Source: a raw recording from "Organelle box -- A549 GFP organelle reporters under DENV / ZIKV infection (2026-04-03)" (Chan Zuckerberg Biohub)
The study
Live A549 human lung adenocarcinoma cells, each well carrying one GFP-tagged organelle marker, were imaged in 3D on a spinning-disk confocal every 6 h, in two uninfected wells, one dengue-infected well and one Zika-infected well.

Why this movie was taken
It is one field of uninfected control well B6, one of 17 control fields with this marker, for comparison with 9 dengue and 9 Zika fields. It was not chosen for what it shows. Left: GFP-tagged MAP1LC3B, a marker for autophagosomes, as a maximum projection that may not span the whole cell depth (reduced in size, gamma 0.7, fixed contrast; the brightest parts can saturate). Right: label-free phase of the same field, a single plane, so the panels need not match in depth. 0.352 µm per pixel. Only 4 frames, at 0, 6, 12 and 18 h after the first frame; cells can move, divide or detach unseen between them. In infected wells, filming began a few hours after virus was added. No channel shows nuclei or infection. Bleaching, drift and focus are uncorrected. Fields of one well may overlap and are not independent replicates.

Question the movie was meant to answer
Without virus, how do the amount and distribution of the GFP-MAP1LC3B signal, and the cells' shape and number, compare across 18 h?

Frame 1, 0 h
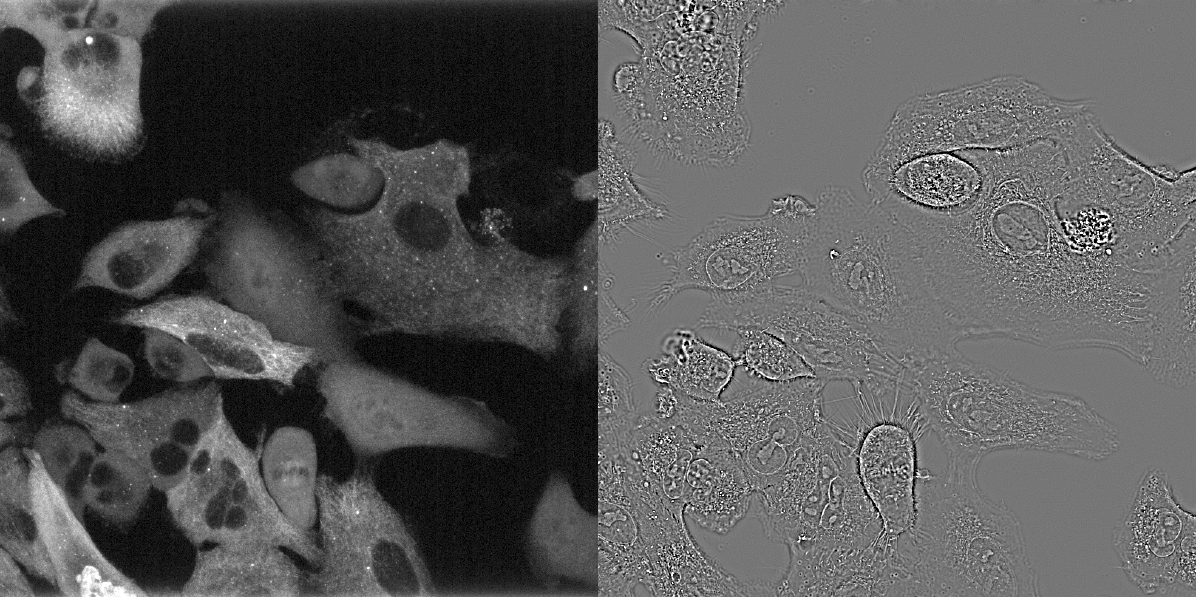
These A549 cells carry GFP on LC3B, a protein that moves between two pools. Most is soluble in the cytoplasm; when autophagy is engaged, some is coupled to lipid on forming autophagosomes and appears as puncta. Fusion with acidic lysosomes then dims the GFP, so puncta report the balance between formation and clearance, not flux. This uninfected well sets the baseline against which dengue and Zika effects can be judged.

At 0 h the cells look mostly basal: LC3B is largely diffuse, with scattered small puncta, and is excluded from many nuclei. The brightest spread cells show fine filaments, radiating toward the edge in one and running lengthwise in another. LC3 is known to bind microtubules, so these probably trace that network. Expression varies widely, and some cells clear in phase are almost dark in GFP, so brightness alone cannot rank autophagy.

The culture is subconfluent, with free substrate to spread into. One rounded cell is anchored by retraction fibres and has a band across its middle, suggesting metaphase. Several dark nuclear profiles in cells of the lower cluster suggest multinucleate or lobed nuclei. A blebbed cell and a granular clump suggest some death or debris even without virus.

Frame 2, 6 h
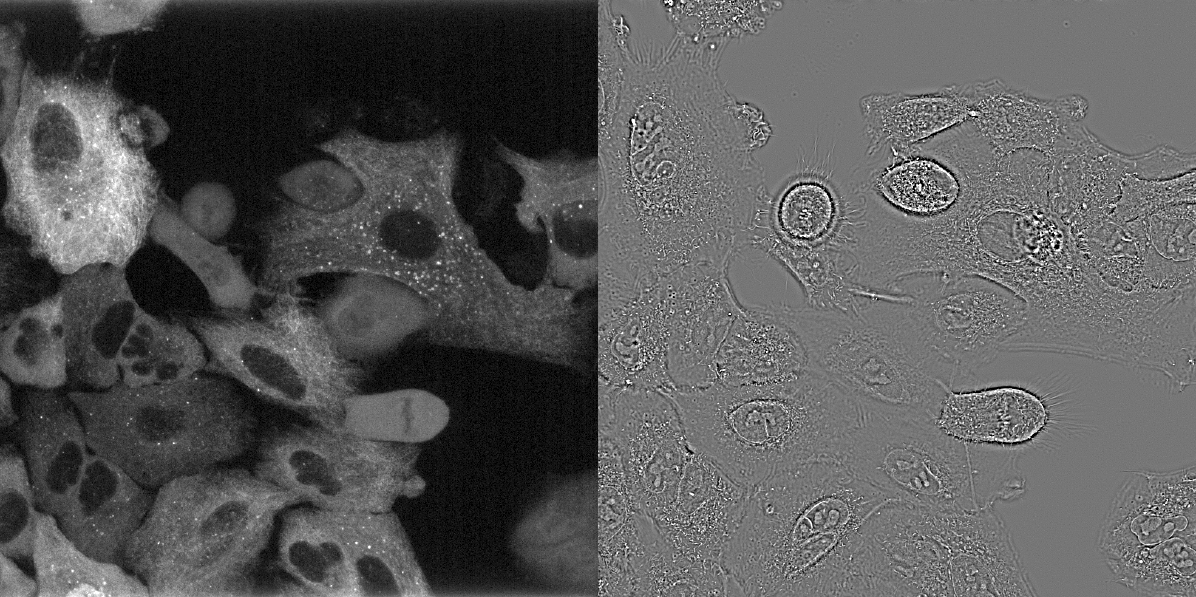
Over these 6 h the uninfected culture keeps proliferating and closing up. The bright upper-left cell has spread against its neighbours, with its LC3B-decorated filament network still visible, and the lower cluster occupies more of the free substrate; LC3B-bearing cells now cover about 61% of the field, up from 53%. Two cells are rounded on retraction fibres: one has a clear plate across its middle, dark in GFP where chromosomes exclude LC3B, so it is in metaphase; the other is probably mitotic. Metaphase normally lasts under an hour, so the plated cell is probably not the one from 0 h, although 6 h gaps prevent tracking it. A third rounded cell, oval and without a plate, has kept its shape beside the large spread cell since 0 h.

LC3B remains mostly diffuse, but bright puncta in the large spread cell have risen about fourfold in density and lie mostly near its nucleus. The granular clump, which at 0 h lay beside this cell and carried LC3B puncta of its own, now overlaps it next to the nucleus, so the cell may have engulfed debris or merely slid under or over it. Autophagosomes, LC3-associated phagocytosis or slowed lysosomal clearance could each explain the puncta. This rise is not culture-wide, because a smooth cell nearby still has almost none. Clustered nuclear profiles persist, supporting multinucleate or lobed nuclei in some cells.

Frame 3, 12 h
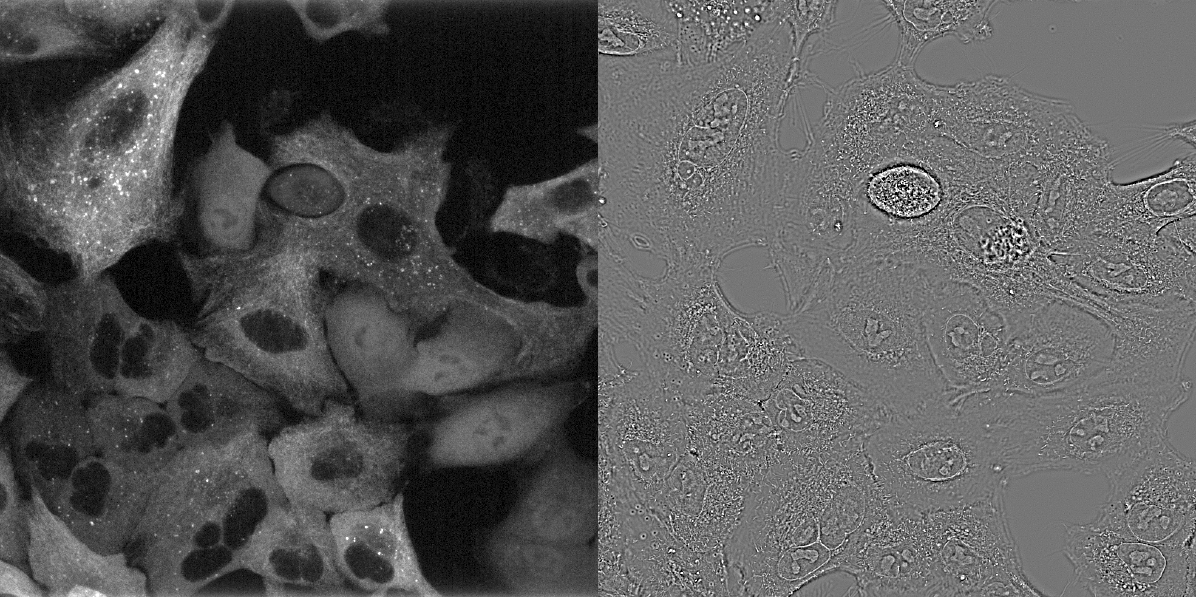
The uninfected cells keep proliferating and filling gaps, now covering about two thirds of the field. The metaphase cell has left mitosis: no plate remains, and smooth, similarly bright cells now lie spread around its site, two of them probably its daughters. The other rounded cell has gone too, but only one flat smooth cell is evident where it and a neighbour lay, so its outcome is unknown. Interphase nuclei of the smooth cells hold about as much LC3B as the cytoplasm, with dark nucleoli, whereas nuclei of the lower cluster hold under half. The smooth type has been present since 0 h, so this looks like a stable difference between cells; soluble GFP-LC3 readily occupies nuclei in other lines (PMC2843706).

The bright upper-left cell has elongated, and its LC3B has shifted from a haze over filaments toward many larger puncta around and below the nucleus. Autophagosomes are probably accumulating there, through increased formation or slower clearance. In the cell overlapping the granular clump, bright puncta have become fewer and dimmer, from about 2.0 to 1.2 per 100 µm², though still above 0 h. Its 6 h rise has partly reversed while the clump remains, although a small focus change could contribute.

The oval cell has stayed rounded since 0 h, too long for ordinary metaphase. The dark gap that lay along one side at 0 h now rings it almost completely, so it may sit in a hollow of its neighbour or inside it; no LC3B-rich rim supports an LC3-coated vacuole.

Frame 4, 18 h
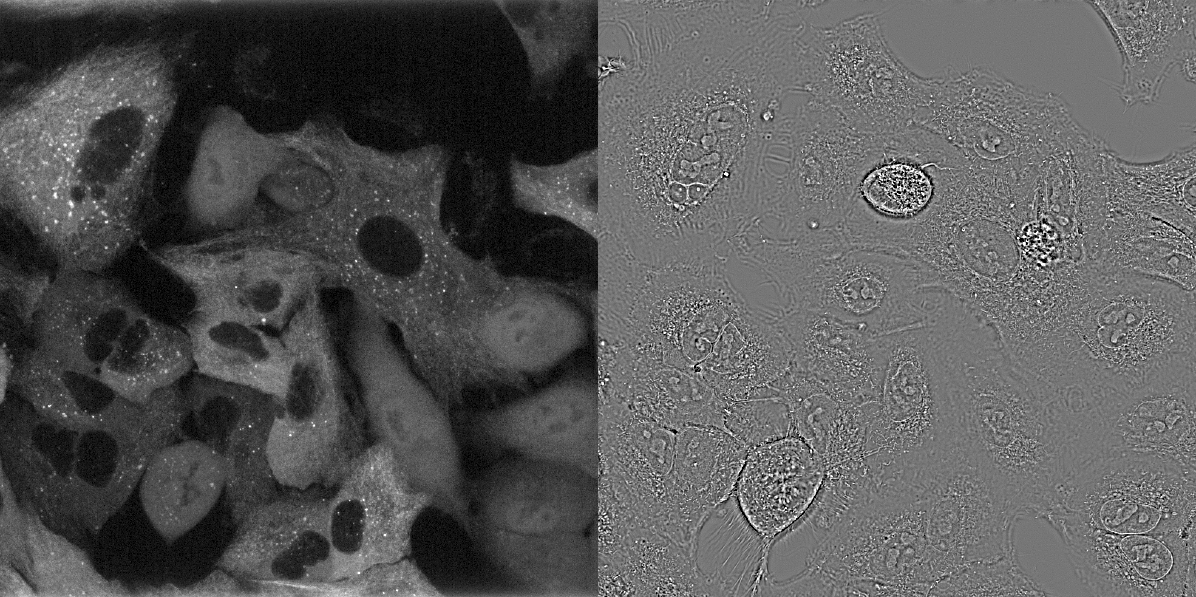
The uninfected monolayer is still dividing and rearranging, although its cover no longer grows. In the lower cluster a compact cell on retraction fibres has an irregular, branched dark mass at its centre, no visible nuclear envelope, and LC3B spread through the rest of the cell. This is probably prometaphase, or a metaphase plate seen obliquely, and its rounding has pulled open the gap around it. A flat cell with a three-part nucleus that lay close by at 12 h is no longer seen and may be this one. It retains some small puncta; autophagosome formation is repressed in mitosis elsewhere, but LC3 puncta can outlast their formation by about 30 min (PMC7138195).

Where one central cell had a single large nucleus, two similarly bright cells now sit face to face with smaller nuclei, probably daughters of a division missed between frames. The bright dot at the gap between them may be a midbody remnant. The smooth, LC3B-rich cells have moved apart.

Puncta persist in the bright upper-left cell, while its diffuse LC3B has fallen to about half its 6 h level. Other cells kept theirs, so bleaching alone does not explain this; spreading, dilution or turnover could. Two small bodies beside its nucleus, bounded and containing nucleolus-like dots in phase since 12 h, are probably micronuclei or small nuclear lobes. Puncta have clearly increased in the brighter of two neighbouring cells whose nuclei abut, and slightly in the clump-bearing cell. The oval cell remains rounded at 18 h, arguing further against normal mitosis.

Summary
LC3B cycles between a soluble pool and a lipid-bound pool on autophagosomes, so the puncta in these uninfected A549 cells report formation minus clearance. At 0 h most LC3B is diffuse, with few puncta and, in some bright cells, filaments that probably trace microtubules. By 6 h the bright upper-left cell has spread, and a large cell overlapped by a granular clump has about four times the density of bright puncta. By 12 h that rise has partly reversed, while the upper-left cell has accumulated many larger puncta. At 18 h those persist as its diffuse LC3B falls, and one cell of an abutting pair gains puncta. Individual cells therefore shift their autophagosome balance without virus and out of step with one another.

The culture also proliferates and spreads: probable metaphase plates appear at 0 and 6 h, probable daughters at 12 and 18 h, and another probable mitotic cell at 18 h, whose rounding opens a gap in the lower cluster. Several cells keep multiple or lobed nuclear profiles throughout.

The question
The movie answers this partly. All four frames show a mostly diffuse signal with strong differences between cells and no uniform rise or fall; mean field signal changes by less than about 10%. Puncta do increase in a few cells: the clump-bearing cell, highest at 6 h and still above its 0 h level at 12 and 18 h; the upper-left cell at 12 and 18 h; and one cell of the abutting pair at 18 h. Most cells remain flat and attached, and LC3B-bearing cells cover about 53, 61, 68 and 67% of the field at 0, 6, 12 and 18 h. Cell number probably rises through division, but cells crossing the field edges prevent a reliable count. Uncorrected bleaching and focus, saturation and limited projection depth prevent exact comparison of total signal, and flux was not measured. One field cannot define the control range: three other control fields also fill in over 18 h, and many of their cells carry more prominent puncta.

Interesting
1. A group of smooth cells, present from 0 h, lacks obvious puncta and holds about as much LC3B in the nucleus as in the cytoplasm, against under half in the lower cluster. The smooth metaphase cell at 6 h probably produced two of them, and flat cells of this type were not evident in three other control fields. They could be a clone with low autophagy, or one carrying cleaved or lipidation-deficient reporter. Nuclear LC3 alone does not decide this, since normal and lipidation-deficient GFP-LC3 both enter nuclei in other lines (PMC2843706). The pattern is clear, the cause a guess. Short-interval lineage imaging, bafilomycin treatment and blots of sorted cells for free GFP and lipidated LC3 would test it.

2. An oval cell stays rounded at one site in all four frames, so probably for 18 h, and a dark gap rings it almost completely at 12 h. It could be internalized (entosis), arrested or poorly attached. Confidence in persistence is fairly high, in mechanism low. Confocal stacks with membrane, DNA and phospho-histone H3 labels would separate these.

3. Multiple or lobed nuclear profiles recur in the lower cluster, and in other control fields, suggesting failed cytokinesis or nuclear deformation; the bright upper-left cell probably carries micronuclei. Not every pair counts, because one apparent binucleate cell is two cells with abutting nuclei. The profiles are clear but their origin is unknown. DNA and lamin staining with imaging every few minutes would distinguish them.

